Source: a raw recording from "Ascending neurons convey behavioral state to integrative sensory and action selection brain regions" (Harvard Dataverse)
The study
The authors screen ascending neurons, which project from the fly's ventral nerve cord to the brain, recording their axons by two-photon microscopy while the fly behaves on a ball.

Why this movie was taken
It represents one of 50 driver lines; different lines label different neurons and are not controls for each other. Adult female Drosophila. Top: side camera, fly facing right. Bottom: simultaneous cross-section of the neck connective; cyan is OpGCaMP6f (calcium), red is tdTomato (activity-independent), whitish is both. White outlines and magenta numbers (0, 1) are burned-in axon ROI marks, not fluorescence. 300 frames at 30 frames/s, 0-9.97 s; the two-photon image updates only about 4.3 times/s. Two-photon scale about 0.17 µm/pixel horizontally; vertical and camera scales unknown. CO2 puff from a needle in front of the fly at 8.0-8.5 s (±0.2 s). The 10 s window was picked automatically from fluorescence traces. The panel is noisy, compressed and not dF/F, so small changes may be hidden; black or warped margins are probably padding or motion correction.

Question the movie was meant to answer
Does fluorescence in the labelled axons change with the fly's behaviour or the puff, and if so, when?

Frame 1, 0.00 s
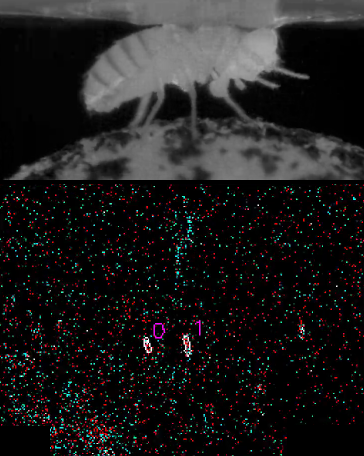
The system is a loop between the fly's two nerve centres. Ascending neurons have their cell bodies in the ventral nerve cord, which drives the legs and abdomen, and send axons through the neck to the brain. From other work, such neurons can tell the brain what the body is doing, such as walking, resting or grooming, so it can interpret sensation and choose the next action. Here the driver line labels a small set of them, and the neck connective is cut optically in cross-section, so each axon appears as a small spot. Spikes open voltage-gated calcium channels, and OpGCaMP6f brightens as calcium rises; tdTomato, indifferent to activity, marks where the axons are and helps expose movement artefacts. The test is whether calcium follows spontaneous behaviour or the later CO2 puff, which may act as odour and wind.

At the start, the tethered fly supports itself on the ball with several legs, but one frame cannot separate standing from a pause in stepping. The two marked axons, probably a left-right pair near the midline, show mainly tdTomato inside their outlines and little clear OpGCaMP6f, consistent with low calcium. Sparse photons and the drawn outlines make that baseline provisional.

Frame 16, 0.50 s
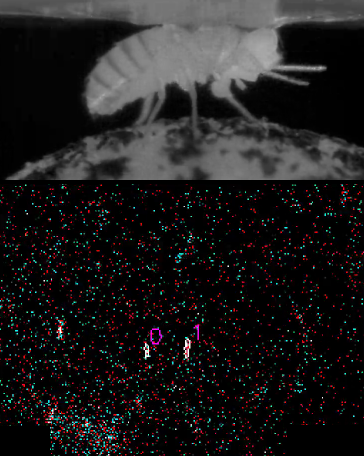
The fly is grooming its front end while its other legs hold the body still. Both forelegs are off the ball, extended ahead of the head: they spread apart, come together, fold back against the head at about 0.27 s, then reach forward again. This is probably a head sweep between bouts of leg rubbing, which in other work moves debris from the head to the legs and then off them. The remaining visible legs stay planted and the ball does not turn, so this settles the earlier uncertainty: the fly is standing and grooming, not pausing in its stride.

The two marked axons show no clear OpGCaMP6f rise as the forelegs sweep, so there is no sign yet that they report this grooming, though few photons and slow sampling could hide a small response. An unmarked lateral spot appears with both fluorophores together, which suggests tissue movement through the imaging plane more than a calcium rise.

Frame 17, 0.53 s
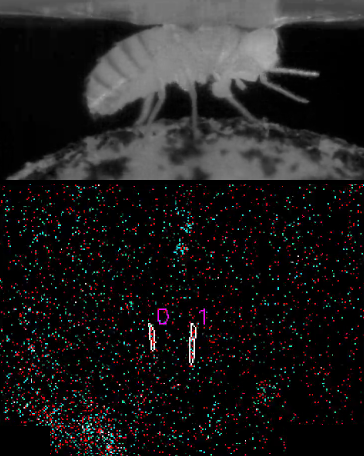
The fly keeps grooming with its forelegs. Over these 33 ms both are still stretched ahead of the head, and they dip and spread slightly, probably one part of a rubbing or sweeping stroke. The standing legs and the ball stay still.

The neck tissue has moved since the last two-photon image. Both marked axons shift the same way, by roughly 1 µm sideways, and their outlined profiles lengthen. A shared shift suggests the connective is being pushed or tilted through the optical section, perhaps by the fly's own grooming effort, rather than the axons changing shape. The unmarked lateral spot has lost tdTomato and OpGCaMP6f together, which strengthens the earlier reading that it was tissue passing through the plane.

Inside the outlines tdTomato still dominates, with a few OpGCaMP6f pixels in axon 1 that are no convincing gain. Larger outlines therefore do not mean more calcium, and neither axon shows a convincing response to grooming yet.

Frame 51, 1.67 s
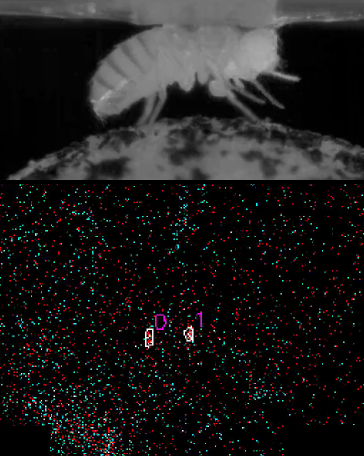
The fly moves from cleaning its head to what is probably three-leg rubbing, in which the forelegs scrub a middle leg. The forelegs sweep up over the front of the head at about 0.9 s, then come down and reach forward again. Meanwhile the middle leg that stood vertically leaves its foothold and swings forward beside the other middle leg; by about 1.3-1.5 s it is off the ball and stretched toward the forelegs. The two hind legs and other middle leg appear to carry the body, and the ball hardly turns, so this is a change of grooming target rather than the start of walking. Leg circuits in the nerve cord must be redistributing support while coordinating the cleaning strokes.

The two axons still show mainly tdTomato, with only scattered OpGCaMP6f pixels. They shift together again during the sweep, then settle into shorter, rounder profiles, which fits continued tissue motion. Neither head sweeping nor freeing the middle leg brings a convincing calcium rise.

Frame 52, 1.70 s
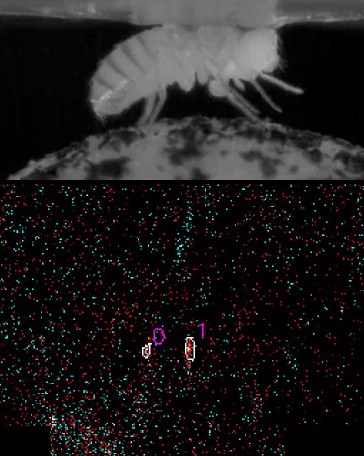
The fly is still grooming, but the freed middle leg is leaving the forelegs. In 33 ms it swings down and back until it lies almost alongside the supporting middle leg, with its tip close to the ball. The forward-most foreleg dips and the other draws back slightly. This is probably the middle leg being released from a three-leg rub and returning toward its foothold, although one step cannot exclude a stroke within the rub. The hind legs stay planted and the ball does not turn, so it is not a walking step.

Both axons have moved together along the same axis since the last two-photon image, up to about 0.23 s earlier, while axon 0's profile shortens and axon 1's lengthens. Opposite size changes during a shared shift suggest the connective is tilting or deforming as the body moves. Axon 1's larger profile fills with tdTomato, and axon 0 holds only a few OpGCaMP6f pixels, no convincing calcium rise.

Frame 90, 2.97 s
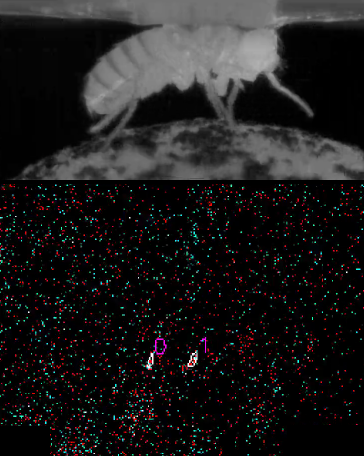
The fly stops grooming, stands almost motionless for about 0.7 s, then starts to walk forward. By 1.90 s the freed middle leg is back on the ball, supporting the reading that it was being released from the rub. The forelegs come down toward the surface at about the same time, and the legs and ball then barely move until 2.63 s. The ball starts rolling toward the abdomen at 2.67 s; by 2.77 s the forelegs are reaching forward, and by 2.97 s the hind legs have swept far back and the middle legs have changed position. Legs driving the ball backward mean forward walking, so the nerve cord has probably switched from cleaning strokes to rhythmic stepping.

Both axons shift together as walking begins, and their profiles shorten and tilt, while the lateral patch carrying both fluorophores fades, so the connective is again moving through the section. Neither axon shows a convincing OpGCaMP6f rise during rest or these first steps. With only one or two neck images since onset, a slow walking response could still follow.

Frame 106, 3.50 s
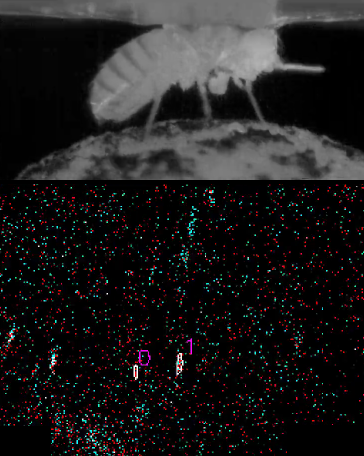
The fly is now walking fast and steadily, so the nerve cord's leg circuits are producing regular step cycles. The ball keeps rolling toward the abdomen, and nearly the same leg posture returns about every 0.13 s from 3.2 s onward, roughly 7-8 steps per second, with the two forelegs reaching ahead in turn. At 3.23 and 3.50 s, roughly three legs bear on the ball while a foreleg swings, which fits the alternating tripod known in walking flies, although overlapping legs and a frame rate of only four images per step prevent a firm reading of gait.

The connective shifts again between 3.23 and 3.33 s: both axons move about 2.5 µm sideways, axon 0's profile shrinks, axon 1's lengthens, and lateral spots carrying both fluorophores reappear. Walking therefore probably deforms the neck tissue. An unmarked midline streak brightens at 3.10 s, but tdTomato rises there with OpGCaMP6f, so motion through the plane is the likelier cause. Inside the marked axons tdTomato still dominates; with over 0.8 s of walking, a strong, rapid calcium response looks less likely, while a weak or slow one remains possible.

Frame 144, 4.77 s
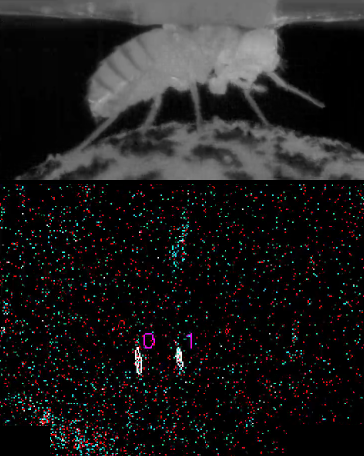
The fly walks on with one brief halt, and the first plausible calcium response in the marked axons now emerges. The forelegs reach ahead and return and the ball rolls toward the abdomen until about 4.35 s. At 4.37-4.50 s the ball stands almost still with the legs gathered on it, and stepping then restarts, so the leg circuits can stop and resume within a fraction of a second.

OpGCaMP6f becomes more evident in and around axon 0 from about 3.6 s and in axon 1 from about 4.3 s, where it outweighs tdTomato in each neck image up to 4.77 s, across the halt. A gain relative to tdTomato fits calcium building over repeated spikes, perhaps telling the brain that the fly is walking. It lags walking onset by about 0.9 s in axon 0 and 1.6 s in axon 1, which could reflect slow accumulation or a signal too weak to see earlier. The few pixels and uneven timing keep this tentative.

Both axons shift together by about 3 µm near 4.1 s, then about 4.6 µm back past their starting place, with their spacing nearly constant at about 7 µm. Motion could still contribute, but sideways displacement alone would not favour OpGCaMP6f. The midline streak brightens too, but tdTomato rises there as well, so its change is weaker evidence for calcium.

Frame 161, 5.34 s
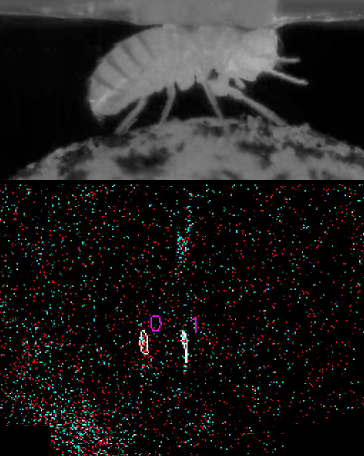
The fly walks forward until about 5.07 s, stalls, and then begins to back up, so its leg circuits switch the direction of the power stroke. Through the first part the legs keep trading stance and swing and the ball rolls toward the abdomen. At 5.07-5.24 s the ball almost stops, and at 5.20 s a leg, probably a hind leg, swings up behind the abdomen. From 5.27 s the ball rolls toward the head, which in flies on a treadmill marks backward walking (PMC6197219), a gait driven mainly by the hind legs (PMC7710706). Both forelegs are off the ball at 5.30-5.34 s while the other four legs bear on it, so this paired lift belongs to the reversal; no rub or sweep is seen. It comes well before the puff, so it is probably spontaneous.

Axon 1 still contains OpGCaMP6f at about 4.97-5.14 s, but the latest neck image, taken just before the reversal, shows mainly tdTomato inside axon 0 and little interior in the narrowed axon 1. Calcium may be falling as forward walking ends. However, both axons shift together in that same image and the paired lateral spots vanish, so tissue moving through the plane could explain the loss, and the walking response remains tentative.

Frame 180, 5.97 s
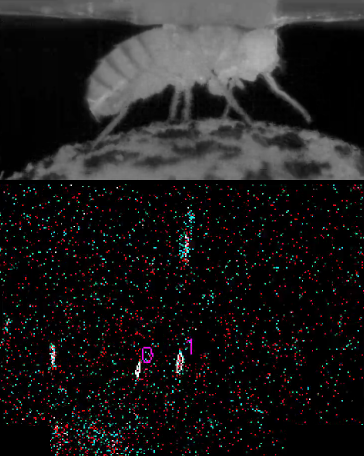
The fly finishes a short backward bout and returns to forward walking, so its leg circuits reverse direction twice within half a second. The ball rolls toward the head until about 5.47 s while the forelegs stretch ahead, stalls for about 0.1 s, then rolls toward the head again at 5.57-5.70 s as a hind leg reaches far back. From about 5.74 s it rolls toward the abdomen, and by 5.87-5.97 s it moves as fast as in the earlier walk while the legs step in turn, so this is renewed forward walking.

The connective moves with this stepping. Both axons shift together and their profiles shrink in the image held from 5.67 to 5.87 s, then lengthen by 5.97 s as the lateral spot returns with both fluorophores. Axon 1's tiny profile holds mostly OpGCaMP6f at 5.67 s, but over very few pixels, and tdTomato is again prominent in it by 5.97 s; axon 0 shows no clear gain. Neither backing nor the first 0.2 s of renewed walking therefore brings a sustained calcium rise, which weakens the walking response without excluding a slow or small one.

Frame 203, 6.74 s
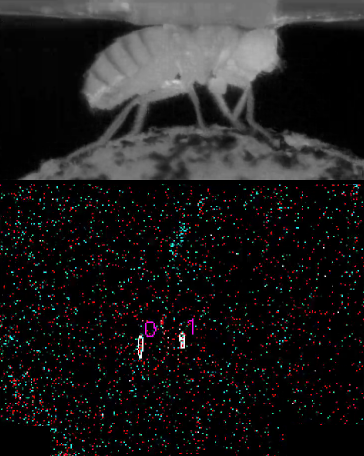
The fly takes more forward steps, then slows almost to a stop, so the nerve cord has probably switched from rhythmic stepping to postural support. The forelegs trade reach and contact and the ball keeps rolling toward the abdomen to about 6.4 s. At 6.47 s one foreleg is stretched out ahead of the head and the ball is slowing. By 6.60 s the forelegs are down, and the ball only creeps on at about a fifth of walking speed before stopping at 6.74 s. This halt is too short to tell standing from a pause.

Axon 1 fills with OpGCaMP6f in the neck image held across 6.24-6.34 s, while axon 0 stays mixed with tdTomato. In the next image axon 1 has lost that signal, and tdTomato is the clearer signal in both axons after the halt. This modestly revives a walking response in axon 1. The axons lie within about 1 µm of the same place sideways at 6.60 s without the signal, so sideways displacement alone does not explain it. But axon 1's profile also shrinks and the lateral spots come and go, so tilt, or noise in a single image, remains possible.

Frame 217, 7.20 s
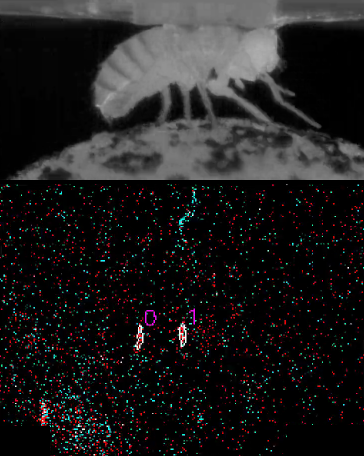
The fly ends its halt, so that standing was a short pause, and after one forward push it backs up again. The ball only rocks slightly until about 6.97 s while a hind leg is brought in under the body. A foreleg reaches out level with the head by 7.00-7.04 s as the ball rolls briefly toward the abdomen. From 7.07 s the surface rolls toward the head, carrying planted legs forward with it, while the abdomen bends down. This is probably a step or two of backward walking, with the leg circuits reversing the direction of their power stroke, as at 5.3-5.7 s. It too precedes the stated puff time, so it is probably spontaneous.

Both axons shift together and axon 1's profile lengthens, but tdTomato still dominates inside them, so the reversal brings no visible calcium rise yet. The unmarked midline streak becomes sharper but no clearly richer in OpGCaMP6f, while a lateral patch carrying both fluorophores returns, so tissue entering the plane could explain its sharper outline.

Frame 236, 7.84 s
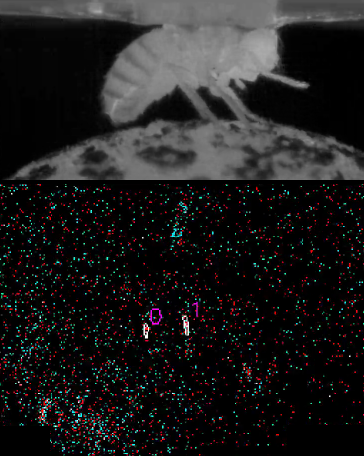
The fly completes the backward push and then goes back to foreleg grooming, so its leg circuits switch from moving the body to bracing it. The ball rolls further toward the head until about 7.33 s, which supports the reading of a short backward bout, and then only rocks slightly under the planted legs. One foreleg is already level with the head at 7.30 s. Both are off the ball by about 7.34 s, and by 7.70-7.84 s the two come together and overlap in side view between spreads, probably the start of a rub. Unlike the paired lift during the reversal at 5.34 s, this one lasts about 0.5 s on a nearly still ball. It begins before the stated puff, even allowing for the timing error, so it is probably spontaneous.

Neither axon shows a convincing OpGCaMP6f gain across the switch. Axon 0's profile shortens, lengthens and shortens again while tdTomato remains the clearer signal in both, which fits continued deformation of the connective. The midline streak stays OpGCaMP6f-rich but becomes patchier.

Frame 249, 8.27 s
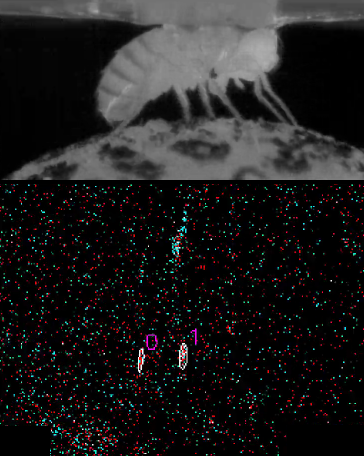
The fly breaks off grooming and starts to back up, so the leg circuits shift from cleaning strokes to stepping in reverse. The forelegs spread at 7.90 s and close again by 7.97 s, which supports the foreleg rub suggested earlier. They descend by 8.07 s, and one is on the ball at 8.10-8.14 s. At 8.20 s what looks like a hind leg sticks out behind the abdomen, and by 8.27 s legs are back on the surface and the ball, nearly still until 8.20 s, is rolling toward the head. A hind leg swung rearward before that roll fits the start of a backward step, as at 5.20 s. The timing overlaps the puff, so this may be avoidance of wind or CO2, but the fly also backed up near 5.3-5.7 and 7.1 s without it.

Both axons shift together and lengthen as the connective moves, yet tdTomato still dominates inside them, with no convincing OpGCaMP6f rise to puff or reversal so far. The midline streak was already denser in OpGCaMP6f by 8.07 s, so the backward step cannot be its cause.

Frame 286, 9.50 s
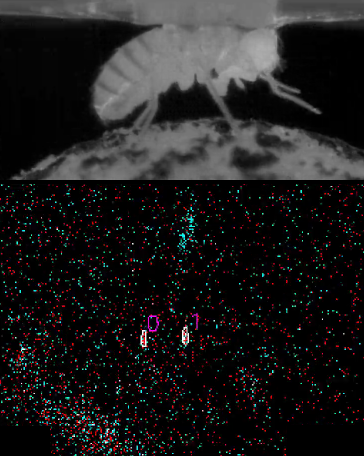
The fly keeps backing in two bouts, then halts with both forelegs raised, so its leg circuits have probably switched from moving the body to bracing it. The bout that began at 8.20 s carries on until about 8.63 s with the ball rolling toward the head throughout. After a stall of about 0.2 s with all legs down, a second bout runs from about 8.84 to 9.15 s as the legs step in turn. The ball is nearly still from 9.17 s, and by 9.40-9.50 s both forelegs are held together in front of the head, probably about to rub. Backing and then raising the forelegs also happened without the puff at 7.1-7.8 s, so the puff is not needed for it. But the bout that starts in the puff window rolls the ball over half as far again as either earlier reversal, and another follows at once, so the puff may have prolonged or strengthened backing; one puff cannot decide.

Both axons shift together by about 2.7 µm and lengthen at 9.10 s, then return, so the connective deforms during backing. TdTomato still dominates inside them through and after the puff, with no convincing OpGCaMP6f response. The midline streak is denser in OpGCaMP6f by 9.30-9.50 s, but tissue motion could explain this.

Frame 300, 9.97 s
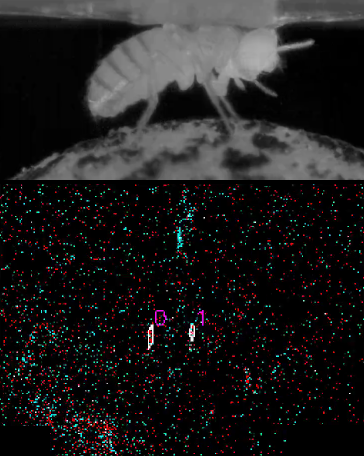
The fly stays braced and uses its forelegs unequally, so its leg circuits are still suppressing stepping while each foreleg moves separately. One foreleg rises to head level by 9.57 s and stays up, while the other drops forward, lifts to meet it at 9.80 s, then drops and begins folding back by 9.97 s. The ball barely turns and the middle and hind legs bear the body as the abdomen lifts slightly. A one-sided head sweep or reach fits better than the symmetrical rub I expected at 9.50 s, though the two forelegs meet only briefly and contact with the head is not resolved.

Both axons shift together by about 1 µm and axon 0's profile lengthens, while tdTomato remains the clearer signal in both. A lateral tdTomato-rich spot appears and vanishes, and the midline streak stays OpGCaMP6f-rich, so the connective is still moving through the section.

Across the excerpt, neither axon shows a convincing response to grooming, backing or the puff. The OpGCaMP6f gains during forward walking, clearest in axon 1, remain tentative because they did not recur consistently.

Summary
Ascending neurons carry signals from the nerve cord, which drives the legs, to the brain, and calcium in their neck axons reports their activity. Over 10 s the fly's leg circuits moved through several modes. It groomed its head and then probably rubbed a middle leg (0-1.7 s). After setting the legs down and standing, it walked forward from about 2.7 to 5.1 s, with a brief halt at 4.4-4.5 s, backed up in two short pushes (5.3-5.7 s), then walked forward again and slowed to a halt by 6.7 s. It backed up at 7.1-7.3 s, raised its forelegs (7.3-8.1 s), backed up again at 8.2-8.6 and 8.8-9.15 s, and ended braced with its forelegs off the ball.

TdTomato dominated both marked axons almost throughout. OpGCaMP6f rose relative to it in a run of neck images only during forward walking: in axon 0 from about 3.6 s and in axon 1 at about 4.3-5.1 s, with a single further image in axon 1 at 6.1-6.35 s. The connective shifted and deformed repeatedly, so these gains remain tentative.

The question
The movie answers this partly. Fluorescence may rise with forward walking: the best evidence is the run of neck images from 3.6 to 5.1 s, when both axons gained OpGCaMP6f relative to tdTomato, more in axon 1. Such a run is unlikely if the images are shuffled at random, but I picked it after seeing it, and a comparison of all walking with all other time was not decisive. The rise lagged walking onset by about 0.9 s (axon 0) and 1.6 s (axon 1) and recurred for only one image after walking resumed at 5.7 s, so it could reflect slow calcium build-up, tissue motion or noise. Axon 1 also showed OpGCaMP6f in a tiny profile at 5.67 s, too few pixels to interpret. Grooming (0-1.7 s), backing (7.1-7.3 and 8.2-9.15 s) and the final foreleg movements brought no convincing change. Neither did the puff (8.0-8.5 s), but it overlapped grooming and backing and came only once, so a small response cannot be excluded. Normalised traces over many bouts are needed.

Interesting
1. The fly backed up before the puff (5.3-5.7 and 7.1-7.3 s) and again during and after it (8.2-8.6 and 8.8-9.15 s), and twice then raised its forelegs together. Reversal is therefore partly internally generated. Yet the bout beginning in the puff window rolled the ball over half as far again as either earlier one, so the puff may strengthen it. I am confident of the reversals, not of the puff's part. Comparing bout rate and length with and without puffs would test it.

2. Axon 1 showed clearer OpGCaMP6f gains than axon 0. If the two are a left-right pair, the difference could encode turning or one-sided leg load. Confidence is low, because tilt could create it. Comparing left-right OpGCaMP6f/tdTomato ratios with ball rotation would help.

3. The axons shifted together by up to about 4.6 µm sideways between neck images and their profiles changed shape, during walking, grooming and backing, while their spacing stayed near 7 µm. Movement and deformation of nerve cord tissue during behaviour are known from other work (PMC6197219). The fly's own effort probably causes it; I am fairly sure of the movement, less of its cause. Volumetric tdTomato imaging with leg tracking could separate sliding from tilt, and comparison with a calcium-insensitive GFP could show how much apparent signal motion produces.

